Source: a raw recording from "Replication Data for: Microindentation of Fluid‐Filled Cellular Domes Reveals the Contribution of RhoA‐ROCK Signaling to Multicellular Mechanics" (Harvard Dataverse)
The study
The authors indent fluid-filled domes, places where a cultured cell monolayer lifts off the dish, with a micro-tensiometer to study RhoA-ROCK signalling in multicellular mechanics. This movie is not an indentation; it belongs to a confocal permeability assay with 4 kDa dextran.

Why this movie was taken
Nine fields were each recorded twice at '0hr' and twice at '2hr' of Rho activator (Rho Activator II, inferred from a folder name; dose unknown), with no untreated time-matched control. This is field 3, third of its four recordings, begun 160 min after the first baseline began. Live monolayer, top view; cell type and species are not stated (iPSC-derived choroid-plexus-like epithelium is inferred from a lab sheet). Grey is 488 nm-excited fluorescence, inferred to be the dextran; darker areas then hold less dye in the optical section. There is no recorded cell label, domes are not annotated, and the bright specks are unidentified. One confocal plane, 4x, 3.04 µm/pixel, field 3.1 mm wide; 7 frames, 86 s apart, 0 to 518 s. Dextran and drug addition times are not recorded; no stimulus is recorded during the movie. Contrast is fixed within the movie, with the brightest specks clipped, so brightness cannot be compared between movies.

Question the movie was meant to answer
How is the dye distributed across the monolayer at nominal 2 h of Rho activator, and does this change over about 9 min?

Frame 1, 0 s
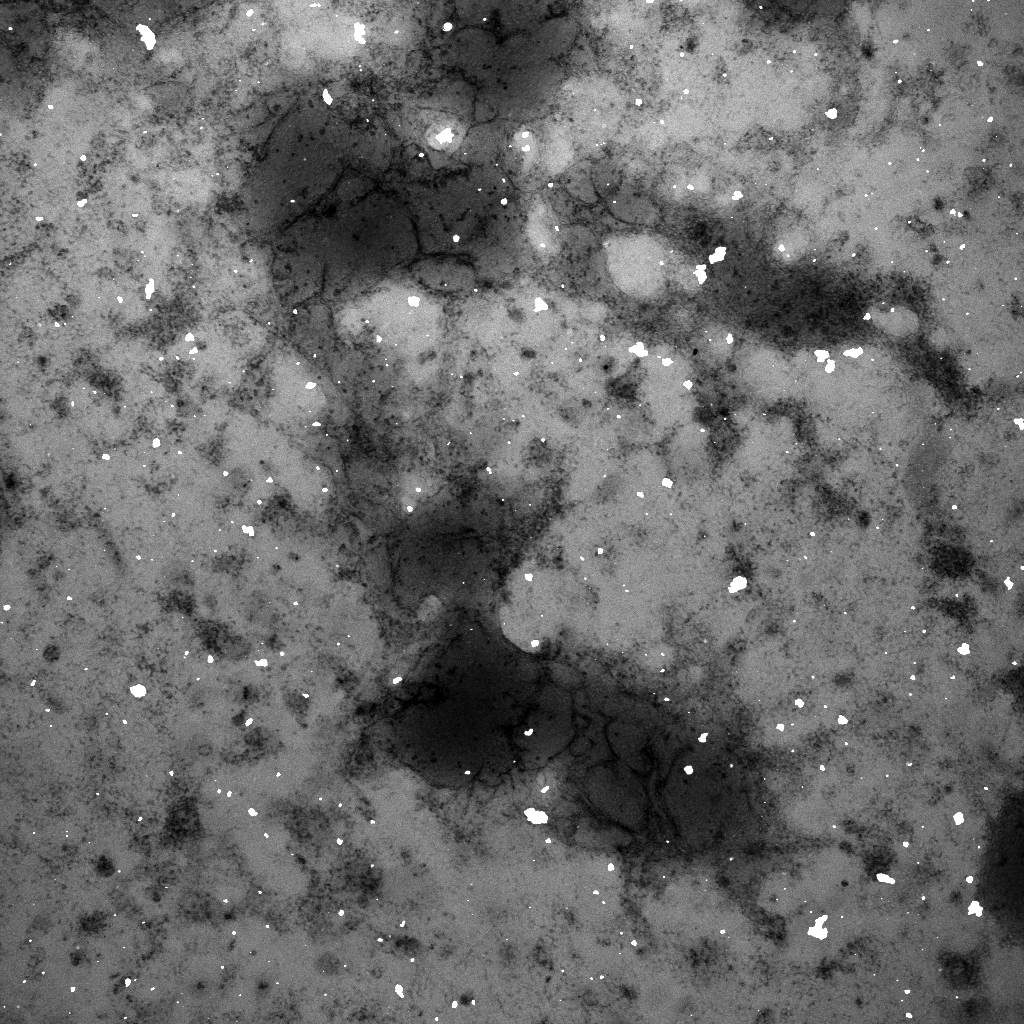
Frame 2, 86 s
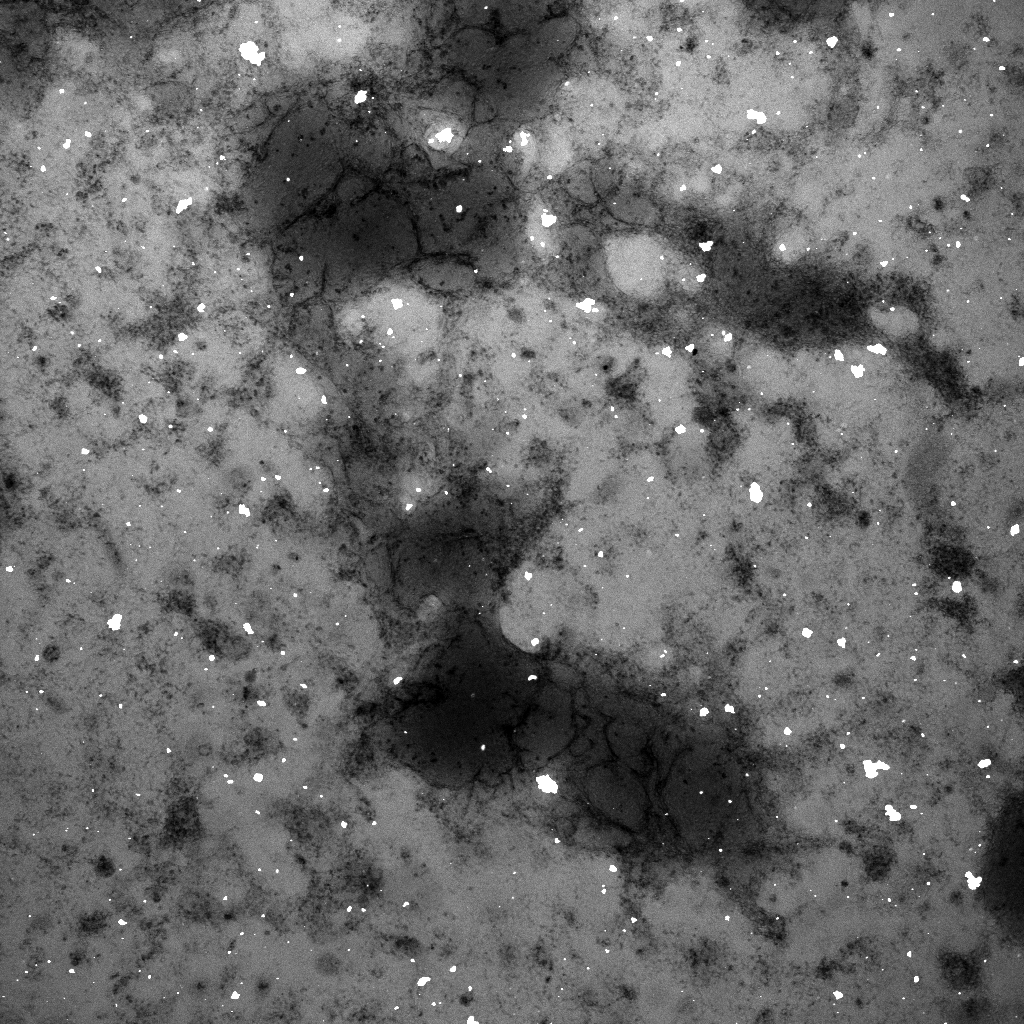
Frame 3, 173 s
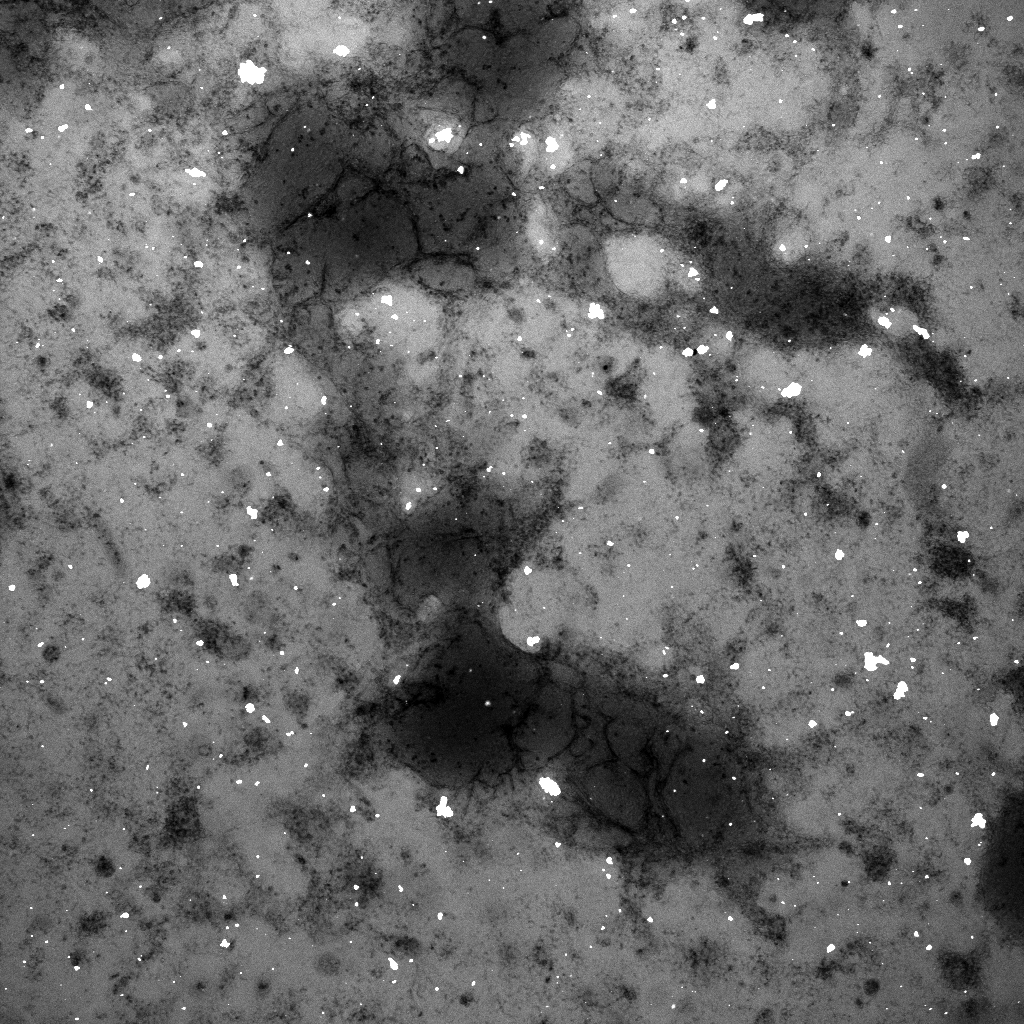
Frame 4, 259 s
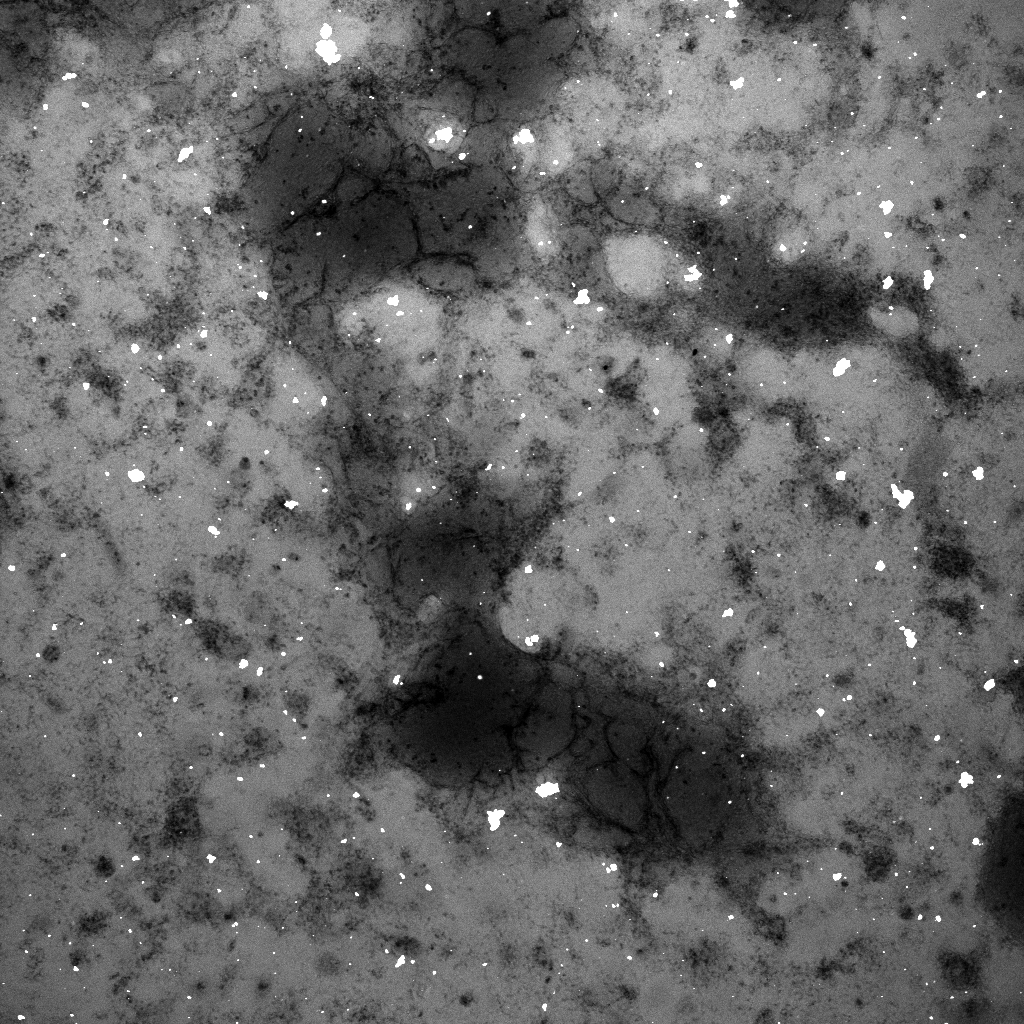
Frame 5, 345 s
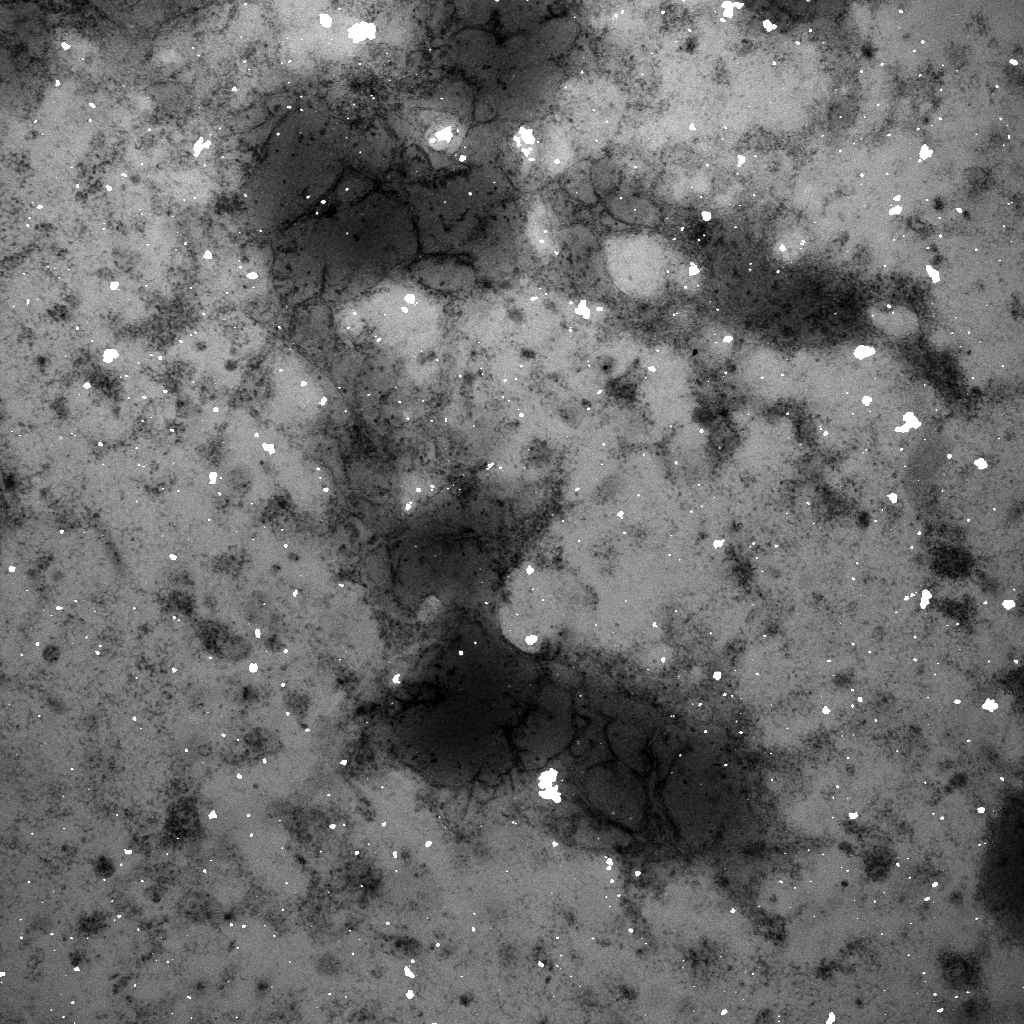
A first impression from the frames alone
One probable dome compartment brightens alone while its immediate neighbour stays level. Seen: the earlier measurements give a rise of about 14% of displayed level relative to dye-rich areas over 518 s, with every interval upward, while the adjoining and upper dim areas stay within about 1%. The lobe also rose by roughly 8% in the first baseline recording, less regularly. Inference: the lobe may be a separate fluid compartment with its own slow leak, or its roof may be sinking through the section. A field-wide gain or focus change would not be so local, but a tilt or height change of this lobe could be. The earlier rise argues against a drug-specific cause.

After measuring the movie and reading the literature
One dome lobe brightens while its neighbour stays level
In a cell sheet bathed in fluorescent dye, one dark blister-like lobe brightened steadily over nine minutes while the adjoining lobe did not, and the movie cannot show whether the lobe changed shape, took in dye or shifted relative to the focus.

Three tests that would settle the cause could not be run: a z-stack, a second dextran size and an untreated control. One that could be run went against my first reading. Across 11 dim areas in the four 2 h fields, brightening did not go with inward movement of the roof (rank correlation 0.05; 3 of 6 rising and 3 of 5 non-rising areas contracted). So I no longer use contraction as evidence.

What is seen is solid. The sheet is bathed in what is inferred to be small fluorescent dextran, and dark areas are probably domes whose fluid excludes it. In the lower complex one smooth, very dark lobe adjoins a paler, ridged one. Relative to dye-rich areas the dark lobe rises in 6 of 6 intervals, by 17% in one region and 22% in a slightly larger, aligned one. The base is so dark that the percentage flatters it: the gain is 3-4 grey levels, about 3% of the bath level, against 0.41 +/- 0.49 in bright patches. The rise is already there in unaligned, unnormalised levels. The ridged neighbour stays within about 1%, and the mid dim area falls 3%. The rise fades across the dividing ridge and is gone by x=570. 'Alone' is slightly too strong, since a right-edge area rises about 5%.

It is not unique. In 2 of 3 other 2 h fields one dome brightens beside a level or darkening area; in the third, two dim areas rise. At baseline the same lobe rose only weakly (+1.1 levels, null SD 0.7). Drug dependence cannot be tested.

The cause stays open. Uniform filling should brighten the lobe most where the section holds most dome fluid, but the rise is as large on the south-west slope as in the core, and this model explains none of the pattern. Rim and core climb together with no visible dye front. This slightly favours a change in height or tilt of the lobe. Against it, a symmetric sinking roof fits badly, and the footprint hardly changes. A one-sided leak spreading by diffusion is not excluded. Nor is focus or tilt drift: nearby areas changing in opposite directions speak against it, but 6 of 11 dim areas rise and the stage did drift slightly.

Slow spontaneous swelling and shrinking of single domes is already reported, and dextran entry with lumen collapse is described in organoids. What remains new is only that two adjoining lobes differ in this trend within minutes. The source paper was not readable here. I rate this real, of modest interest, and unexplained.

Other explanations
1. Compartment-specific dye leak, through the roof or the south-west rim, about 0.3. For: steady rise, sharp fall at the dividing ridge, dark features rise less than smooth areas (2.34 against 3.60 levels), fixed footprint. Against: uniform filling does not fit, no dye front, small long-term gain. An off-centre leak balanced by diffusion is not excluded, and leak and deflation can occur together.
2. Focus or stage-tilt drift acting on domes of different height, about 0.2. For: the run-3 fields share a small xy stage drift; 6 of 11 run-3 dim areas rise; f5 and run 1 f7 rise broadly; the lobe's pattern is tilted. Against: dye-rich tissue and the ridged neighbour stay flat, and nearby areas change in opposite directions. Not testable without z data.
3. Noise, particles, bleaching, laser flicker or xy drift, about 0.05. Masked, normalised and aligned; the rise is several null SD.
4. Rho activator effect: untestable, no untreated time-matched control.

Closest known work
Nearest: PMC10690596 (opened, passages read). It states that untreated epithelial domes fluctuate slowly in volume (citing Latorre 2018 and Ishida-Ishihara 2020), that tension differs between domes, and attributes contraction to local loss of integrity and/or reduced permeability. Same: individual, spontaneous dome change. Differs: AFM, no tracer.
PMC12807866 (opened, passages read): 3-5 kDa dextran entry into pancreatic organoid lumens measured alongside lumen collapse after a claudin-binding toxin. Same: small dextran as leak reporter. Differs: closed organoids, induced leak.
PMC10329037 (opened, passages read): spontaneous fluctuations in MDCK dome volume; no tracer in the passages read.
PMC8305272 (search abstract only): review of the leak pathway.
What is left as new: two adjoining lobes of one dome complex differing in tracer brightness trend over minutes, with unknown cause.

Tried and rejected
Inward motion of roof features as evidence for deflation: the lobe's value is real against bright-tissue null (-0.88% against 0.23 +/- 0.25, synthetic controls pass; z -3.8 without frame 1), but it does not track brightening across dim areas, non-rising mid, upper and top areas contract too, the f4 and f1-top domes rise without clear contraction, and the null is bright tissue of different texture. Dropped.
Uniform dye filling and a symmetric sinking roof both fit badly. SVD found no travelling dye front at 86 s spacing. First optical-flow tiles were superseded by the affine fit because x-scan jitter was large (null x SD 0.19 px per tile). Threshold area: below level 20 fell 7086 to 4971 px, below level 50 changed about 1%. The whole lower dim area as one region dilutes the effect to 5.3%.
A check failed on array bounds and was rerun as a check. Raw unclipped data and z-stacks were not available.
Averaging and display: fixed regions, division by dye-rich areas, particle masking and alignment did not create the rise, which is present in unaligned, unnormalised levels (5 of 6 intervals). Contrast is one fixed linear scale within the movie, and the lobe is not near clipping. The percentage is set partly by the unknown black offset. A single confocal plane cannot separate height from dye content.

